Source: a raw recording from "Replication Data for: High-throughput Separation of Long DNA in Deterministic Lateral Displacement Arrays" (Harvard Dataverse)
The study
The authors drive purified, dye-stained DNA of several lengths and concentrations by pressure through PDMS micropillar arrays. Each pillar row is shifted slightly sideways, so particles may either follow the flow or be displaced laterally. There are no cells or enzymes; motion is passive.

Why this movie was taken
It is one of a series at different pressures and two DNA concentrations, made to measure lateral DNA distributions at the array outlet. Here phage T4 DNA (166 kbp) is dilute, 2.3 µg/mL, in 5x TE with 3% beta-mercaptoethanol and Pluronic, 22 °C. Listed pressure is 50 mbar, mean gap speed about 300 µm/s. Sample enters the array along one side, beside DNA-free buffer. Grey is widefield fluorescence of a YOYO dye on DNA; pillars are unstained (pitch about 18 µm, gaps 2.8 µm, row shift 1/50). Flow is inferred to run bottom to top. 10x, 1.6 µm/pixel; 220 consecutive frames, 101.7 ms apart, exposure 100 ms, from 48.84 to 71.12 s of a 120 s recording. Flow start time is unknown. DNA is motion-blurred, and apparent pattern motion may be aliased. Contrast is fixed (gamma 0.7), with slight smoothing; brightness is not comparable between movies.

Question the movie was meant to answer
Where across the array width does dilute T4 DNA leave at this pressure, and does its distribution change over time?

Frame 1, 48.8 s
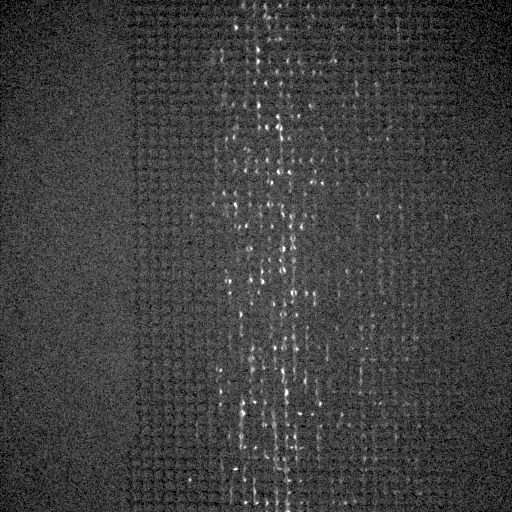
The system is a dilute population of T4 DNA molecules, each a 166 kbp polymer carried passively by pressure-driven buffer through a pillar array. At rest each molecule should be a loose coil a few micrometres across, similar to the 2.8 µm gaps and well above the roughly 0.6 µm critical size expected for rigid spheres in such an array. The pillar columns lean toward the visible array edge in the flow direction, so a rigid coil that size would be bumped along them toward that edge, while smaller particles zigzag with the flow. DNA is soft, though: at about 300 µm/s, shear in the gaps probably outpaces coil relaxation, so molecules can stretch, and their effective size becomes uncertain. The experiment asks where they leave and whether that position holds.

At this moment the DNA occupies mainly a broad band in the array's interior, clear of the nearly empty lanes beside the visible array edge, with a sparser, fainter population on the band's other side. The YOYO signal is broken into separate spots and streaks, as expected at low concentration. Spots recur at the pillar spacing because DNA lingers in the wider pores between four pillars, where the buffer slows; paired spots lie on either side of a lane, next to the slow pockets between successive pillars. The lengthwise streaks mix travel during exposure with possible stretching. One frame cannot separate these, nor show whether the band is stable.

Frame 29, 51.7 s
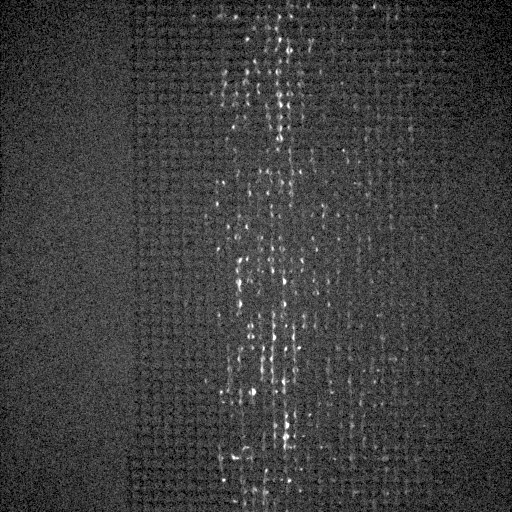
The DNA keeps flowing mainly along the same lanes while the molecules within them turn over, so over these three seconds the distribution looks steady. The dense band keeps its borders, with the strongest YOYO signal still in the lanes at its center-to-far side, the sparser population still beyond it, and the edge lanes still nearly empty. Individual spots do not persist: strings of bright signal form in different parts of the band, and thinner stretches open between them. Random arrival of few molecules would give this patchiness. Because the spots keep changing, DNA is mostly slowing in the pores rather than sticking, consistent with Pluronic-coated surfaces.

Toward the upstream end some DNA changes lanes. Sideways-lying pieces creep through the narrow spaces between successive pillar rows, almost always into the next lane away from the visible edge; about 30 such crossings can be resolved here. The pillar columns lean toward that edge, so these are zigzag steps that keep DNA with the mean flow instead of bumping it along the columns.

The field spans about 0.8 mm, so even full bumping at a 1/50 tilt would shift DNA sideways by only about one pillar pitch. The band's position mainly reflects sorting farther upstream.

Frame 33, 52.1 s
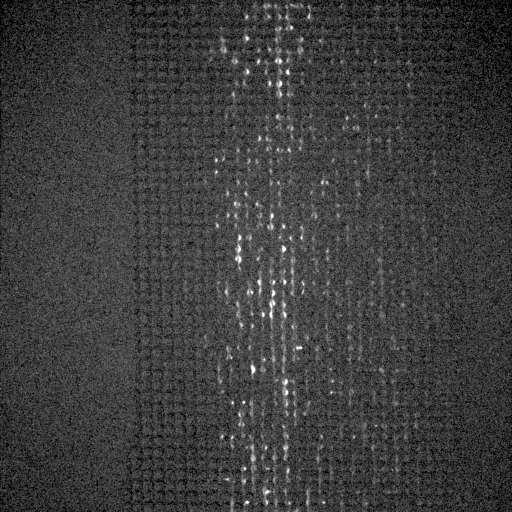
The DNA now moves coherently enough to follow. A bright string in the band's busiest lanes, and another in the lanes nearer the array edge, each climb about four pillar rows in 0.4 s while staying in lane. That is about 180 µm/s in the inferred flow direction, if the pattern is not aliased. Slower average travel than the 300 µm/s gap speed is plausible, since buffer slows between gaps.

Not all DNA keeps pace. One compact spot advances only about two rows (near 90 µm/s), alternately sitting at one row and bridging two, as though slowed in each pore before slipping through. Another lies sideways in the narrow space between two successive pillars, just beyond the busiest lanes. It makes no progress downstream, but since about 51 s it has crept roughly 3 µm sideways, away from the visible edge. It is therefore not simply stuck: it is probably crossing slowly between lanes, through fluid that is nearly stagnant there. In other square pillar arrays, stagnation zones form in just these spaces (PMC10893274).

The strings span three to four rows, more than one row of blur explains at that speed. They could be stretched T4 molecules (contour roughly 56 µm) or several travelling together. The band holds its position.

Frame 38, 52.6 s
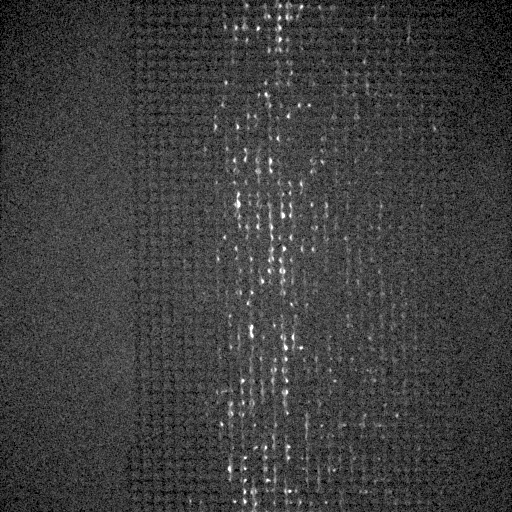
The DNA keeps moving with the buffer, and speed differs between individual molecules or groups. A bright string on the band's edge-facing side climbs just over four rows in 0.5 s, about 150 µm/s. The compact clump, probably the one noted earlier as held up, now covers about three and a half rows in small, regular steps. Its delay was therefore brief; repeated squeezing through gaps or contact with pillars could explain its slight lag. Because these bright objects are isolated and advance less than a row per frame, their upward motion is unlikely to be aliased.

The sideways-lying DNA beside the busiest lanes is still at its row, but it keeps creeping away from the visible edge, by about 5 µm since 51 s, or only a few micrometres per second. Its neighbours stream past at over a hundred. Such slow, one-way sideways drift fits a molecule being carried across the nearly stagnant space between two pillars toward the next lane better than one fixed to the wall. Other sideways pieces near the upstream end drift the same way.

The busiest string becomes more drawn out, through stretching or separation of grouped molecules. The band's borders hold.

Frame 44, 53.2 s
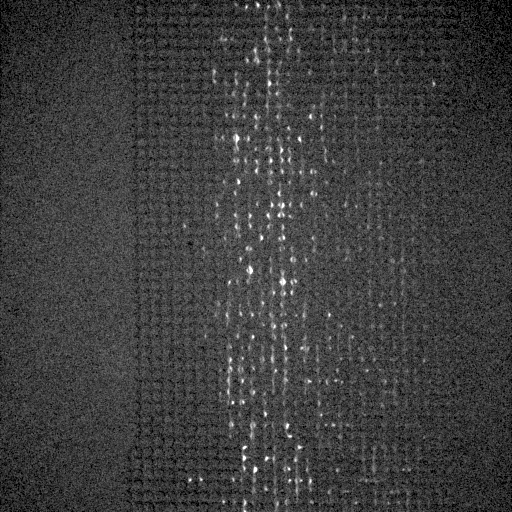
The brightest DNA groups now travel at nearly one common speed, so the earlier lag of the compact clump is not a lasting property. That clump, an elongated one nearer the array edge and the bright cluster in the busiest lanes each advance about 5.3 to 5.9 rows in 0.6 s, roughly 155 to 170 µm/s. The compact clump changes from a short streak to a rounder spot on the way. The coil may have relaxed, but motion blur over almost a full row per exposure could also change its shape.

A few isolated spots outside the dense band appear slower, covering about two to four rows. They may ride slower streamlines close to a pillar wall, floor or ceiling, or touch pillars repeatedly.

The sideways piece beside the busiest lanes is still at the same row and still drifting slowly away from the visible edge, now more than halfway toward the neighbouring lane, after over 2 s between the two pillars. The band's borders stay put. The bright tracked groups follow their tilted lanes, and five rows is too short to expect a step from any one of them, since zigzagging changes lanes only about once per 50 rows. The creeping piece shows, however, that not all DNA stays in its lane.

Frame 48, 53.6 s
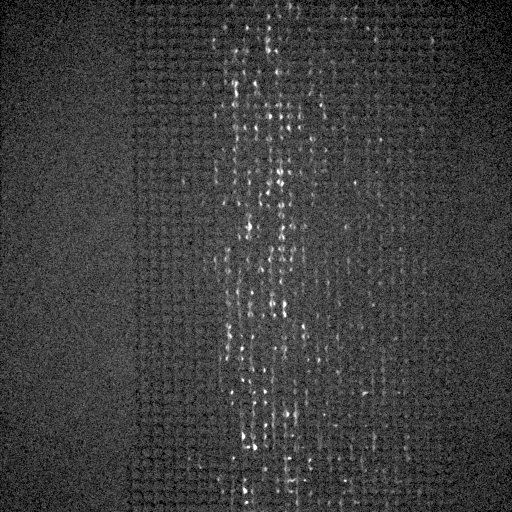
One DNA molecule, or a small group, now completes a change of lane. The sideways piece that has crept between two pillars since about 51 s reaches the next lane away from the visible edge and turns downstream there, moving up about a row by the end. The crossing took roughly 2.5 s for one lane spacing, tens of times slower than travel along a lane. The step is in the zigzag direction, opposite to the lean of the pillar columns, so this DNA is not being bumped at this point.

Speed differences also reappear, even within one lane. The elongated clump on the band's edge-facing side gains about 4.5 rows in 0.4 s, roughly 200 µm/s, and the compact clump about four. In the busiest lane, the bright pair ahead advances only three rows (about 130 µm/s) while the cluster behind gains about four. Because those two share a lane, which lane DNA occupies cannot alone set its speed; its position within the lane, height in the channel, conformation or contact with pillars could.

Two isolated spots, one near the visible edge and one far beyond the band, also cover four rows, so slowness outside the band is not general. The borders of the distribution hold.

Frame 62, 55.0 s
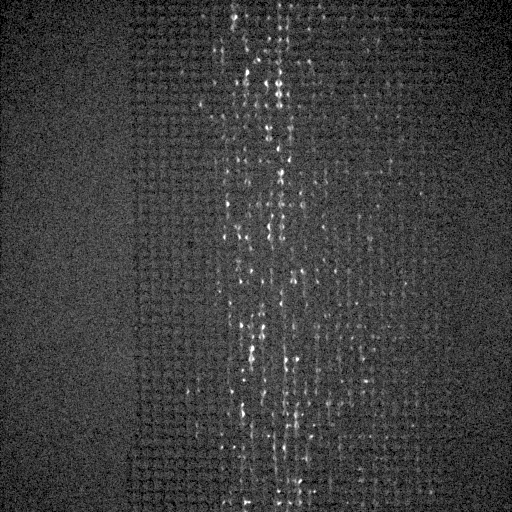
The DNA is carried downstream as a loose train of molecules, most of it at a similar pace, while the lateral distribution stays put. The compact clump advances nearly 14 rows in 1.4 s, about 170 µm/s, and remains in its lane. The trailing end of a DNA-rich stretch, spread over several lanes of the band, moves with it, leaving a sparse stretch behind. Such gaps may reflect uneven supply upstream or chance arrival.

A faint pair between the band and the visible edge gains only about six rows, near 75 µm/s. This sustained slowness fits streamlines close to a pillar wall, floor or ceiling, or frequent pillar contact, better than a single snag. Toward the upstream end, sideways-lying pieces keep passing between pillars, both in the band and beyond it: about 20 crossings can be resolved in these 1.4 s, essentially all away from the visible edge. The piece now lying beyond the band is one of them, partway between two lanes.

Since 52.1 s the clump has passed roughly 27 rows without a visible lane change. This is compatible with bumping, but zigzagging would require only about one change per 50 rows, and other DNA is taking such steps.

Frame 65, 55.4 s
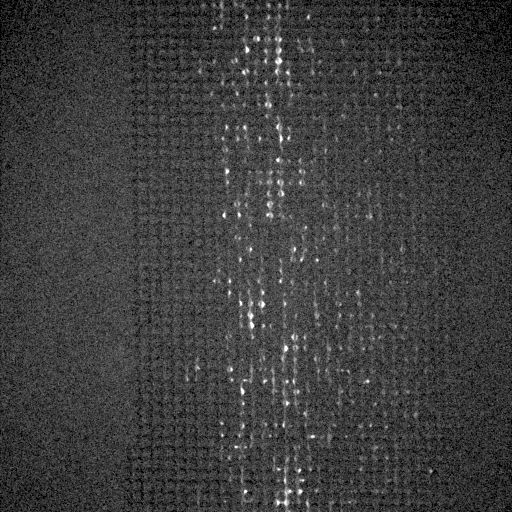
The DNA molecules move downstream at clearly different speeds even side by side, so neighbouring groups are coming apart. In the busiest lanes, two bright groups began almost level. Over 0.3 s, one gains about two rows (near 120 µm/s), with little net movement at the end, while its neighbour gains about three (near 180 µm/s). Another pair in the faster lane gains nearly four. Brief holding at pillars, different positions within the lane, or different heights in the channel could cause this. Such differences would disperse DNA along the flow without shifting it sideways.

Two sideways-lying pieces, one at the band's far border and one beyond it, stay at the same rows while nearby DNA advances. Each sits between two successive pillars and has been creeping a few micrometres per second away from the visible edge, so both are more likely crossing slowly between lanes than snagged or adsorbed. The faint pair toward the edge remains slow, at roughly 80 µm/s, strengthening the case for persistent slow streamlines or repeated pillar contact. The band's borders hold, so the lateral distribution is unchanged.

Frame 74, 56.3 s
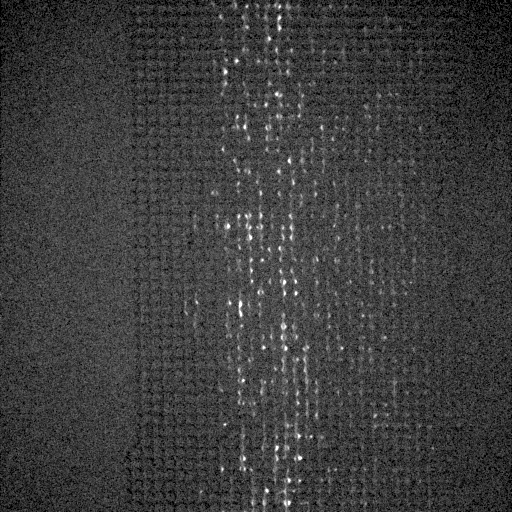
The DNA is still carried downstream, and unequal speeds now both draw groups out and bring others together. On the band's edge-facing side, a bright cluster gains about eight rows in 0.9 s (near 155 µm/s), while a spot ahead in a neighbouring lane gains about five (near 100 µm/s), so the two end almost level. In the busiest lanes, a compact group becomes a broken string about twice as long. Separation of molecules with different delays could explain this as well as stretching of T4 coils.

The faint pair nearer the edge covers about 5.5 rows, near 110 µm/s. This is faster than its earlier 75–80 µm/s, which weakens the idea of a fixed slow streamline and favours intermittent pillar contact or drift across the lane or between heights.

Both sideways pieces at and beyond the far border finish crossing: by about 56 s each has slid from one lane to the next, away from the visible edge, and moves downstream there. A new piece takes up a similar place at the far border by the end. Such single-lane zigzag steps cancel the columns' lean toward the visible edge rather than moving the band, whose borders hold.

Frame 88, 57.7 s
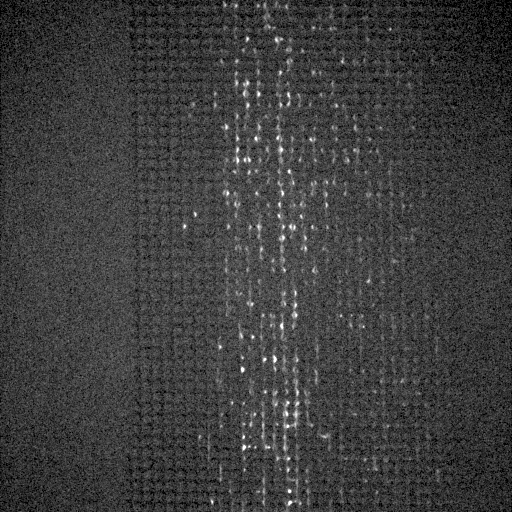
The DNA keeps flowing mainly in lane, and unequal speeds pull apart molecules that started level. On the band's edge-facing side, a bright cluster advances about 12 rows in 1.4 s (near 150 µm/s), while a spot beside it makes only about nine (near 115 µm/s). A streak upstream of them covers nearly 14 rows (near 170 µm/s) and spreads over several.

The pair toward the edge still lags at about 95 µm/s, but its two spots keep pace in adjacent lanes. They probably share a similar position in the flow or similar pillar contact. A link across pillars is less likely, since it would have to unhook at each row.

In the busiest lanes, DNA forms a nearly continuous string about 13 rows long, roughly 230 µm. That far exceeds one T4 contour, so it must be several molecules in file.

A sideways piece at the far border lies between the same two pillars for over a second, then at the end is drawn out toward the next lane away from the visible edge. This looks like another slow zigzag step, preceded by a longer stay than most. The band's borders do not shift.

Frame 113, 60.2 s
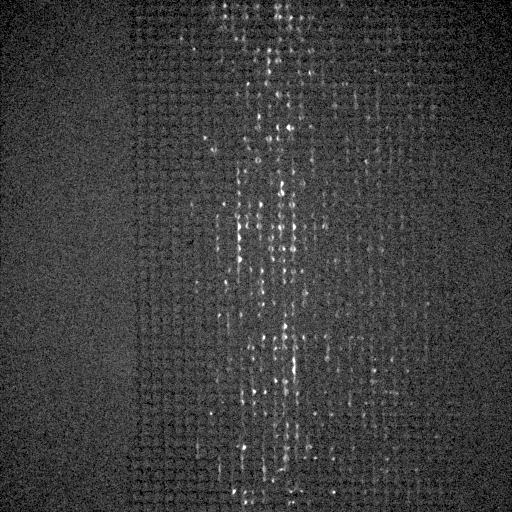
The DNA keeps flowing mainly in lane, with slow molecules on both sides of the dense band, so delay is not tied to one lateral position. Beyond the far border, a compact isolated spot advances only about 11 rows in 2.5 s (near 75 µm/s), in fairly even steps. Persistent slowness fits a path close to a pillar wall, floor or ceiling, or frequent pillar contact, better than one snag.

Toward the visible edge, the paired spots cover about 16 rows, near 115 µm/s, and exchange the lead while staying within a few rows of each other in adjacent lanes. Changing relative position argues against a rigid link, but a flexible connection cannot be excluded.

DNA in the band's edge-facing lanes forms a string about ten rows long, again too long for one T4 molecule, with a sparser stretch ahead. The sideways piece at the far border is gone from its site within about 0.2 s and has probably passed into the next lane. About 25 further crossings, all away from the visible edge, can be resolved at the upstream end. Supply along the flow fluctuates, but the band's borders hold.

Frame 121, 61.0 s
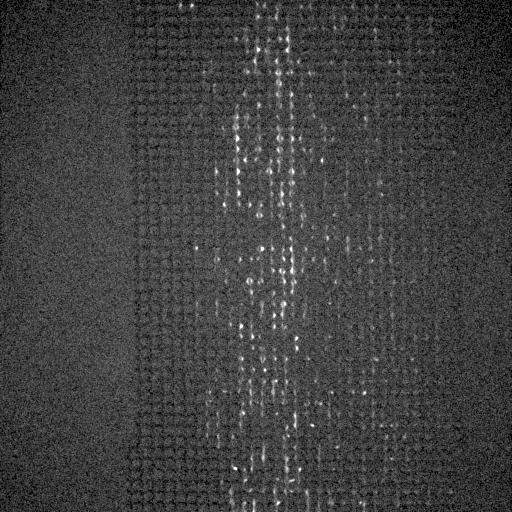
The DNA is carried downstream mostly in lane, and delay now appears as stop-and-go motion as well as slow travel. An isolated compact spot between the band and the visible edge advances only three rows in 0.8 s (near 65 µm/s), lingering at a row before moving on. This fits brief holding in successive pores better than smooth drift near floor or ceiling, at least for this molecule. Nearer the outlet, the outermost pair gains three to four rows, and the trailing spot draws level with its partner, as unequal pauses would produce.

Groups in the busiest lanes cover eight to nine rows, near 185 µm/s. The long string in the edge-facing lanes gains only about six (near 130 µm/s) and keeps nearly its length, so its several molecules probably share similar speeds. A loose association between them cannot be excluded.

None of these groups changes lane, though sideways pieces at the upstream end continue to cross into the next lane away from the visible edge. The band's borders hold, so the speed differences spread arrival times rather than lateral positions.

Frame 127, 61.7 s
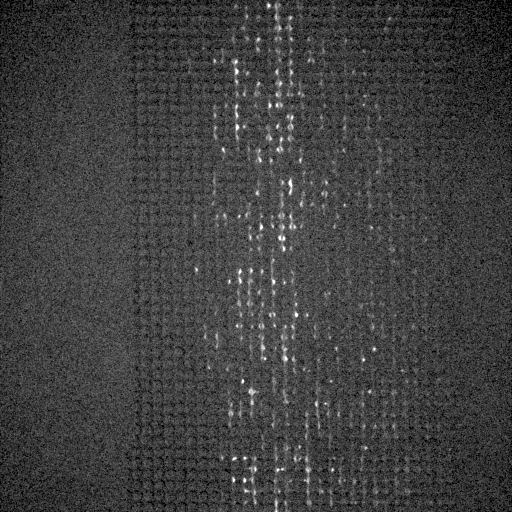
The DNA keeps flowing mainly in lane, and holding is now seen directly. Beyond the band's far border, a compact isolated spot rests at one row for about 0.2 s, hops to the next, and stays there for at least 0.3 s. That is roughly one row in 0.6 s (near 30 µm/s), a pattern that a steady slow streamline would not give. Temporary hooking, weak adsorption or slow re-entry into the gap could explain it. A few rows upstream of it, another compact piece makes no downstream progress but slides sideways between two pillars, several micrometres away from the visible edge in under a second, so part of the apparent holding is slow lane crossing.

In the busiest lanes, a four-row group breaks up: its leading DNA covers about 5.5 to 6 rows (near 170 µm/s) as a bright streak while a gap opens behind it. Several molecules separating is simpler than one T4 chain breaking.

The edge-facing string speeds up from about 130 to 175 µm/s, so its earlier slowness was temporary. The compact spot seen lingering toward the edge can no longer be followed; another appears upstream in its lane. The band's borders hold.

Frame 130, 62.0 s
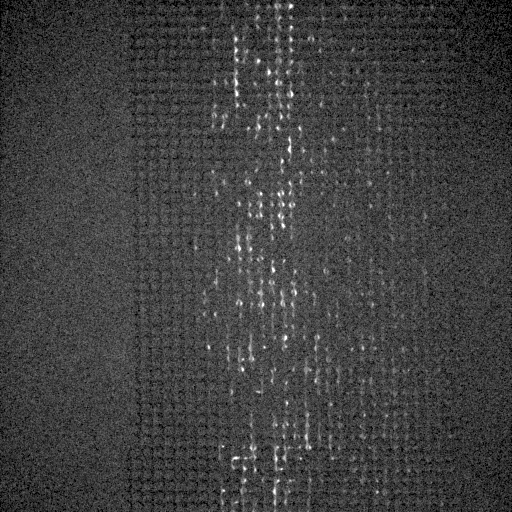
Most DNA stays in lane while unequal speeds keep rearranging it along the flow. In the busiest lanes, a bright streak advances about 3.5 rows in 0.3 s (near 210 µm/s), but the tail of the cluster behind, mostly one lane over, gains only about two, with little movement at the end. The gap between them widens, which fits intermittent holding at pillars; different positions within the lane or heights in the channel could contribute.

The opposite happens in the edge-facing string: its rear gains about three rows and its front about two, so two separated parts close into a nearly continuous file. Catch-up of separate molecules is simpler than recoil of one chain.

Toward the upstream end, DNA on the band's edge-facing side remains at one row and finally lies sideways across neighbouring lanes. It may be draped over a pillar or passing between lanes, as other sideways pieces do here, although following molecules could be replacing it.

The slow spot beyond the far border can no longer be followed securely, so its hold cannot be extended. The band's borders are unchanged.

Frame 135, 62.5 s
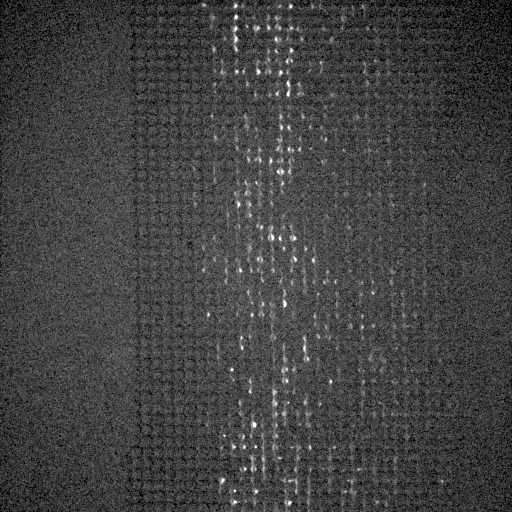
A piece of DNA now hooks around a pillar and slips off, while most other DNA stays in lane at unequal speeds. Toward the upstream end, the sideways-lying DNA remains at one row for about 0.3 s and takes a U shape, bent around the upstream face of one pillar with an arm pointing downstream in the lane on each side. The U then disappears, and compact spots sit one row downstream in both lanes, as if the draped piece had slipped free, though replacement by following molecules is possible. This differs from the straight sideways pieces that slide between pillars into the next lane, of which a few more pass here.

In the busiest lanes, the leading streak gains about five rows in 0.5 s (near 180 µm/s) while the cluster behind gains about three (near 110 µm/s), so their separation keeps growing. The tail of the edge-facing string also covers about five rows as its front leaves the view, so its molecules still travel together.

Just beyond the busiest lanes, a faint file several rows long gives way to a streak spanning about two. If this is the same DNA, its rear caught up with its front; molecules bunching and a stretched chain recoiling both remain possible. The band's borders hold.

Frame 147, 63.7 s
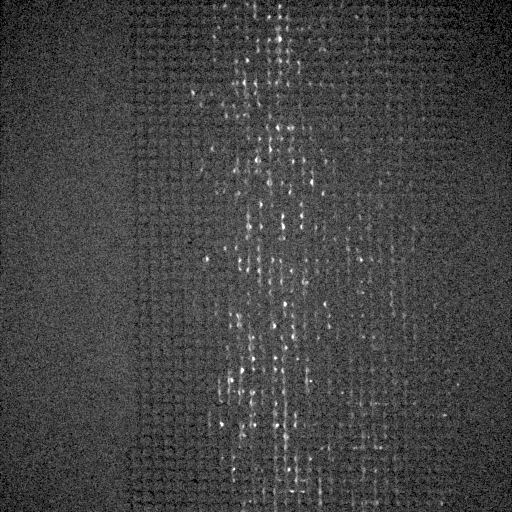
The DNA keeps flowing mainly in lane, and unequal speeds now let one group close on the group ahead. In the busiest lanes, the level front of a multi-lane cluster advances about 10 rows in 1.2 s (near 150 µm/s), while the tail of the preceding cluster makes roughly eight. The sparse stretch between them shrinks by about two rows. Molecules in neighbouring lanes keep the front nearly level, so gaps in supply can survive some dispersion.

Toward the visible edge, an isolated compact spot gains only five rows (near 75 µm/s), in fairly even steps of about one row per 0.2 s. No long stop is evident, so a path close to a pillar wall, floor or ceiling, or brief contact at every pillar, fits better than one snag.

Near the upstream end, DNA lies sideways between pillars at several sites, and about 20 pieces cross into the next lane away from the visible edge. One in the band stays at its row but slides about 6 µm sideways in roughly 0.8 s, then fades from its site at the edge of the next lane. These are slow zigzag steps rather than DNA hung on pillars. The band's borders hold.

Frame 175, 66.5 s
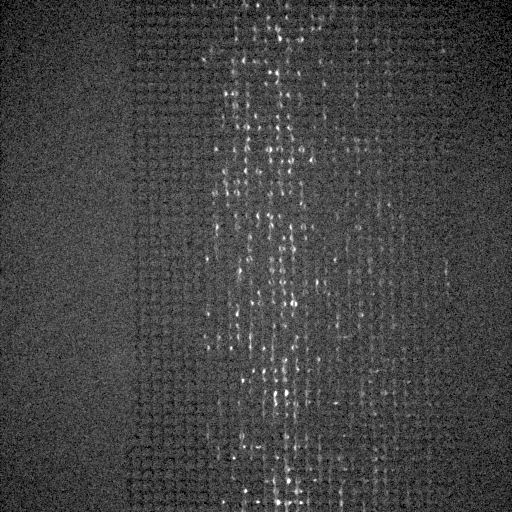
The lateral distribution of DNA holds while most of the molecules making it up are exchanged. At the typical travel speed of about 135 µm/s, 2.8 s carries DNA about 20 rows, nearly half the field. The band's borders, its busiest lanes and the sparse far population nevertheless look much as before. About 18 s have now passed, roughly three field transits, so this steadiness describes successive groups of T4 molecules.

Near the upstream end, a bright pair in adjacent busy lanes advances almost four rows in the last 0.5 s (near 150 µm/s) and stays level, so neighbouring molecules can also keep pace. Well beyond the far border, an isolated piece seems first slow, then faster and drawn into a multi-row streak. If it is one piece, release from pillar contact could explain this; blur limits any claim of stretching.

On the edge-facing side, a spot reappears at the same site, but the first had moved on, so this is replacement. The sideways DNA seen upstream has left its sites, and about 40 further crossings into the next lane, all away from the visible edge, can be resolved. The steady distribution therefore includes continual exchange between lanes, nearly all in one direction.

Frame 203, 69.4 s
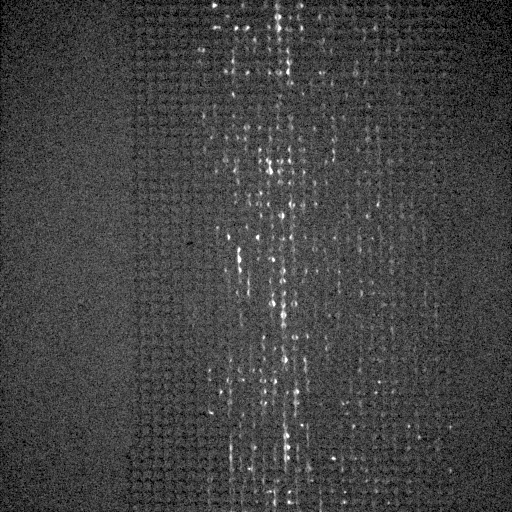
DNA can keep to one lane over long stretches while changing pace and shape along the flow. On the band's edge-facing side, what appears to be one bright clump advances about 22 rows in 2.3 s (near 170 µm/s) without visibly leaving its tilted lane. It goes slower at first, near 125 µm/s, then close to 200, and ends as a streak more than two rows long. Blur at this speed accounts for about one row, so the rest reflects a stretched T4 chain or several molecules in file. Release from pillar contact, or drift from a pillar wall toward the faster middle of the lane, could explain the speed-up.

In the busiest lanes, two compact clusters each gain about nine rows over the last 0.9 s (near 180 µm/s), so the stretch between them largely persists.

Other DNA does change lanes: about 40 sideways pieces near the upstream end, where the clump began, cross into the next lane away from the visible edge. The edge-facing lanes end sparser than before, but the band's borders and busiest lanes hold. This fits uneven arrival of few molecules better than a lateral shift. Twenty-two rows still cannot exclude zigzagging for the clump itself.

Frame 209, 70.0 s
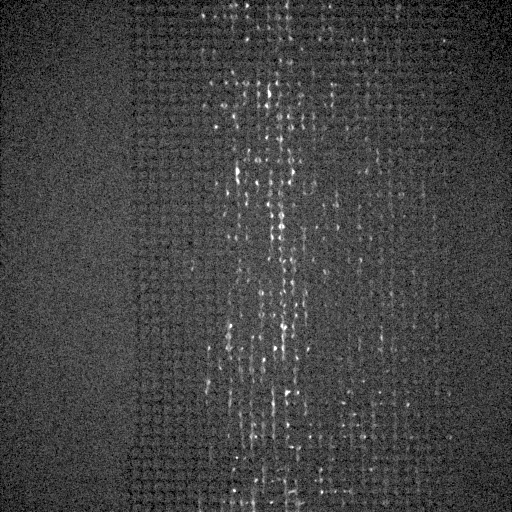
The DNA is carried downstream mostly in lane, with speed still depending on the individual group rather than only on its distance from the edge. On the band's edge-facing side, the bright streak advances nearly eight rows in 0.6 s (about 230 µm/s), among the fastest clear tracks, while shortening from about 2.5 rows to under two. Motion blur should not shrink at sustained speed, so a stretched T4 coil may be recoiling, or molecules in file may be bunching.

In the busiest lanes, a compact cluster gains about 6.5 rows (near 195 µm/s), and just beyond them a fainter file gains nearly five (near 145 µm/s). Far beyond the band, two compact spots appear to make only about three rows, if they are the same pieces, consistent with slow streamlines or pillar contact. At the upstream end, about a dozen more pieces pass between pillars into the next lane away from the visible edge.

One faint molecule travels in the nearly empty lanes toward the edge, so these are not wholly DNA-free. The band's borders and busiest lanes hold.

